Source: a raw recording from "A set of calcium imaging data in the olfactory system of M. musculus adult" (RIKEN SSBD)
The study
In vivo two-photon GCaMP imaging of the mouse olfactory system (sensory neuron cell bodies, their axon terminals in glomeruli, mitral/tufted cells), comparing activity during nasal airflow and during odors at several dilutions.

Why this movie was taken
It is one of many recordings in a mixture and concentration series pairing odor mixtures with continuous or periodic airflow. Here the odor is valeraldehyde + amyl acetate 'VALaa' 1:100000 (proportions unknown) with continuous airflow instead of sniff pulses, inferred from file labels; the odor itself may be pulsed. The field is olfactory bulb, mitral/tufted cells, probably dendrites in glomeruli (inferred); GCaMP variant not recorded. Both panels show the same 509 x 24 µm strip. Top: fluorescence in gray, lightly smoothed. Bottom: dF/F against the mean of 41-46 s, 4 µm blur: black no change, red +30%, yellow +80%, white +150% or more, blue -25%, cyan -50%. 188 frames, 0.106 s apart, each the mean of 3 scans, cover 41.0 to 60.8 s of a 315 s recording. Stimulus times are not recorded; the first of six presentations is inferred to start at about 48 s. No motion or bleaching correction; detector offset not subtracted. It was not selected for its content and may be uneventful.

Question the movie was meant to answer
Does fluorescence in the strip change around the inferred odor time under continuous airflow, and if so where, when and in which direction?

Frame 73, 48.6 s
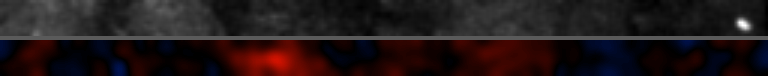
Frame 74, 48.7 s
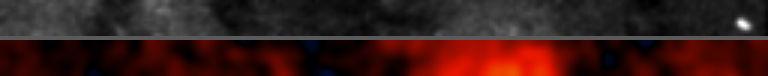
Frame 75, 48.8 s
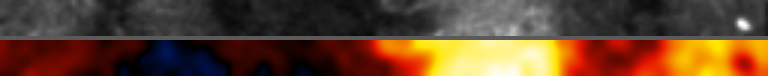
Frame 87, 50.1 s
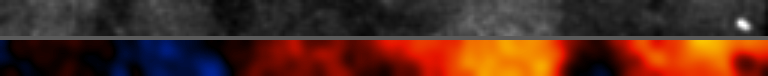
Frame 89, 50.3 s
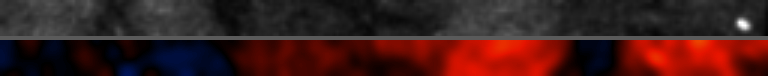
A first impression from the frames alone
Odor response comes in two shared waves about 0.5 s apart despite continuous airflow. Seen: the mid-strip tuft peaks near 49.1 s (about +165%), sags to about +120%, and peaks again near 49.6 s (about +160%). The cell-body tuft (+120/+90/+112%) and the end glomerulus (+24/+14/+21%) follow the same course. The spacing resembles the 0.4-0.6 s gaps inside the pre-odor burst clusters of the weakly labelled glomerulus. Inference: a residual breathing rhythm, two odor puffs, or shared feedback could pattern all three. The almost equal second peak argues against simple adaptation. The background expects no sniff pulses, so the rhythm is unexplained.

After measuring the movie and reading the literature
Two-wave odor response probably follows two odor puffs
Under steady airflow, a patch of mouse olfactory bulb brightens twice about 0.57 s apart after odor onset, in both continuous-airflow recordings opened; two puffs of odor are the likeliest cause, but no record of the odor delivery was available to test that.

What could not be tested comes first: no odor, valve or breathing trace exists, and only the first of six presentations was available. The double wave is measured; its cause is inferred.

In this movie the mid-strip tuft brightens, dips and brightens again, with peaks 0.578 s apart and a dip 18 times the pre-odor noise. The tuft around the labelled cell body does the same. The end glomerulus does so too weakly to count alone, and two other glomeruli do not clearly join. The labelled body hardly moves, no frames repeat, and three-scan averaging could blur but not readily create a dip several frames long.

The second continuous-airflow movie shows the same pair, 0.569 s apart, with correlation 0.995 despite a later onset. So the claim rests on two of two continuous movies, one presentation each. Both periodic movies also have two large waves, 0.544 s apart, but they cannot settle the cause: artificial sniffs at 0.599 s would split any longer odor step. Both start at nearly the same sniff phase (0.66 and 0.63 cycle), have a small third shoulder, and in the end glomerulus much of the dip vanishes after sniff subtraction. The mid and cell-body tufts keep a 33-45% dip, weak support for pulsed odor.

Several measurements speak against my reading. The continuous mid-tuft gaps exclude exactly 0.599 s. Weak pre-odor rhythms pass uncorrected surrogate tests in several regions, and the cell-body tuft in this movie predicts its peaks within about 0.05 s. At the sniff frequency the mid-tuft phase also fits, in both movies. Yet its amplitude there is 1.7% and 0.5%, no more than at neighbouring frequencies, and other regions' phases scatter. Periodic sniffing gives about 20%. Leaking airflow is therefore possible but a poor candidate for a 30-38% dip. The proposed likeness to spontaneous bursts fails: only 7 of 25 gaps fall at 0.4-0.6 s.

I put two odor puffs at about 70%, leaking airflow at 13%, an intrinsic rhythm or feedback at 10%, and an ON/OFF response at 6%. The first reader's two-puff option is thus the best supported but unproven; 'unexplained rhythm' goes too far.

The nearest paper opened, PMC9145232, shows mouse mitral/tufted cells following odor pulses at 2 Hz and faster. What remains is an unconfirmed example of this under artificial continuous flow. The likely source, Iwata et al., Neuron 2017, could not be opened, so whether it plots these waves is unknown.

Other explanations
1. Residual breathing or airflow rhythm under continuous flow, about 13%. For: pre-odor components near 1.6-1.8 Hz beat AR(1) surrogates in 43 end (3.2%, p=0.02), 43 weak (11.1%, 1.84 Hz, p=0.01), 43 mid (2.9%, p=0.01), 41 mid (3.6%, p=0.01) and 41 body (9.8%, p=0.003; also post-odor, 1.52 Hz, p=0.007); 43 G2 passes at 2.0 Hz before and 1.52 Hz after (p=0.02, 0.01). These are uncorrected over 24 region-epoch tests. At the sniff frequency, 43 end and 43 body slightly exceed all flanking frequencies (2.3 vs 1.6; 7.3 vs 6.8). With fitted frequency, 43 body predicts its peaks within about 0.05 s. At fixed sniff frequency, mid-tuft peak phase errors are small in both movies (0.11/0.07 and 0.01/-0.05 cycle). Against: mid-tuft amplitude at the sniff frequency is 1.7% and 0.5%, within flanking frequencies, against about 20% in periodic movies; other regions' phase errors scatter from -0.40 to 0.42 cycle; with fitted frequency mid peaks miss by about 0.14-0.22 s. A small airflow change could still gate odor strongly.
2. Intrinsic bulb rhythm or shared feedback after one step, about 10%. For: shared timing; gap not exactly 0.6 s. Against: ends after two waves; little correlation between regions before odor (about -0.24 to 0.39). Evoked feedback need not show beforehand, so this is not excluded.
3. ON plus OFF response to one pulse of about 0.5 s, about 6%. Against: near-equal peaks in several regions. Not excluded.
4. Motion, light, averaging or display artefact, about 1%.
The burst-cluster link is not supported: weak-glomerulus gaps in the two continuous movies run 0.21-4.13 s; 7 of 25 lie at 0.4-0.6 s.

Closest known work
Nearest opened: PMC9145232 (passages read). Mouse mitral/tufted cells follow fluctuating odor pulses, including 2 Hz and up to 20 Hz. Same: bulb output can follow pulses at this spacing. Differs: electrophysiology, known valve pulses, natural breathing. What is left as new: only calcium waves under artificial continuous airflow, an unconfirmed example of the same behaviour.
PMC3027679 (passages read): in rats, continuous deodorized flow gave no slow rhythm in 27 trials from three rats. Differs: rat, LFP, no odor in that test.
PMC8127944 (passages read): mitral/tufted glomerular calcium signals and plume concentration. Differs: turbulent plumes, breathing mice.
PMC7378796 (Iwata passages only): sniff-locked calcium activity; cites artificially induced airflow in Iwata 2017.
PMC13330860 (passages read): human bulb theta oscillations after a sniff, the nearest support for an intrinsic rhythm. Differs: human, electrical, sniff-triggered.
PMC11001298 (abstract opening only, a check, not opened): bulb encoding of plume intermittency.

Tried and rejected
Run: duplicate frames, saturation, labelled-body motion, column repeat, spectra against AR(1) surrogates, inter-region correlation, wave-phase prediction, spontaneous gaps, deconvolution, wave-shape correlation, then noise-resampled gaps, sniff subtraction and sniff-phase tests. The spectral test finds the 0.60 s rhythm clearly in both periodic movies.
Withdrawn: my earlier use of the periodic movies as independent proof of two pulses, since sniffs alone could split a longer odor step. Also withdrawn: calling pre-odor phase simply inconsistent; some regions match and others do not.
Averaging: three scans per frame blurs timing and could alias rhythms faster than about 4.7 Hz, but it cannot readily make a 30-38% mid-tuft sag lasting several frames. Gamma inversion and the black level alter percentages but cannot create a dip in a monotonic signal. Projection is not involved; the 24 um strip shows one plane. Excerpting to the first presentation limits generality and could hide a different later course.

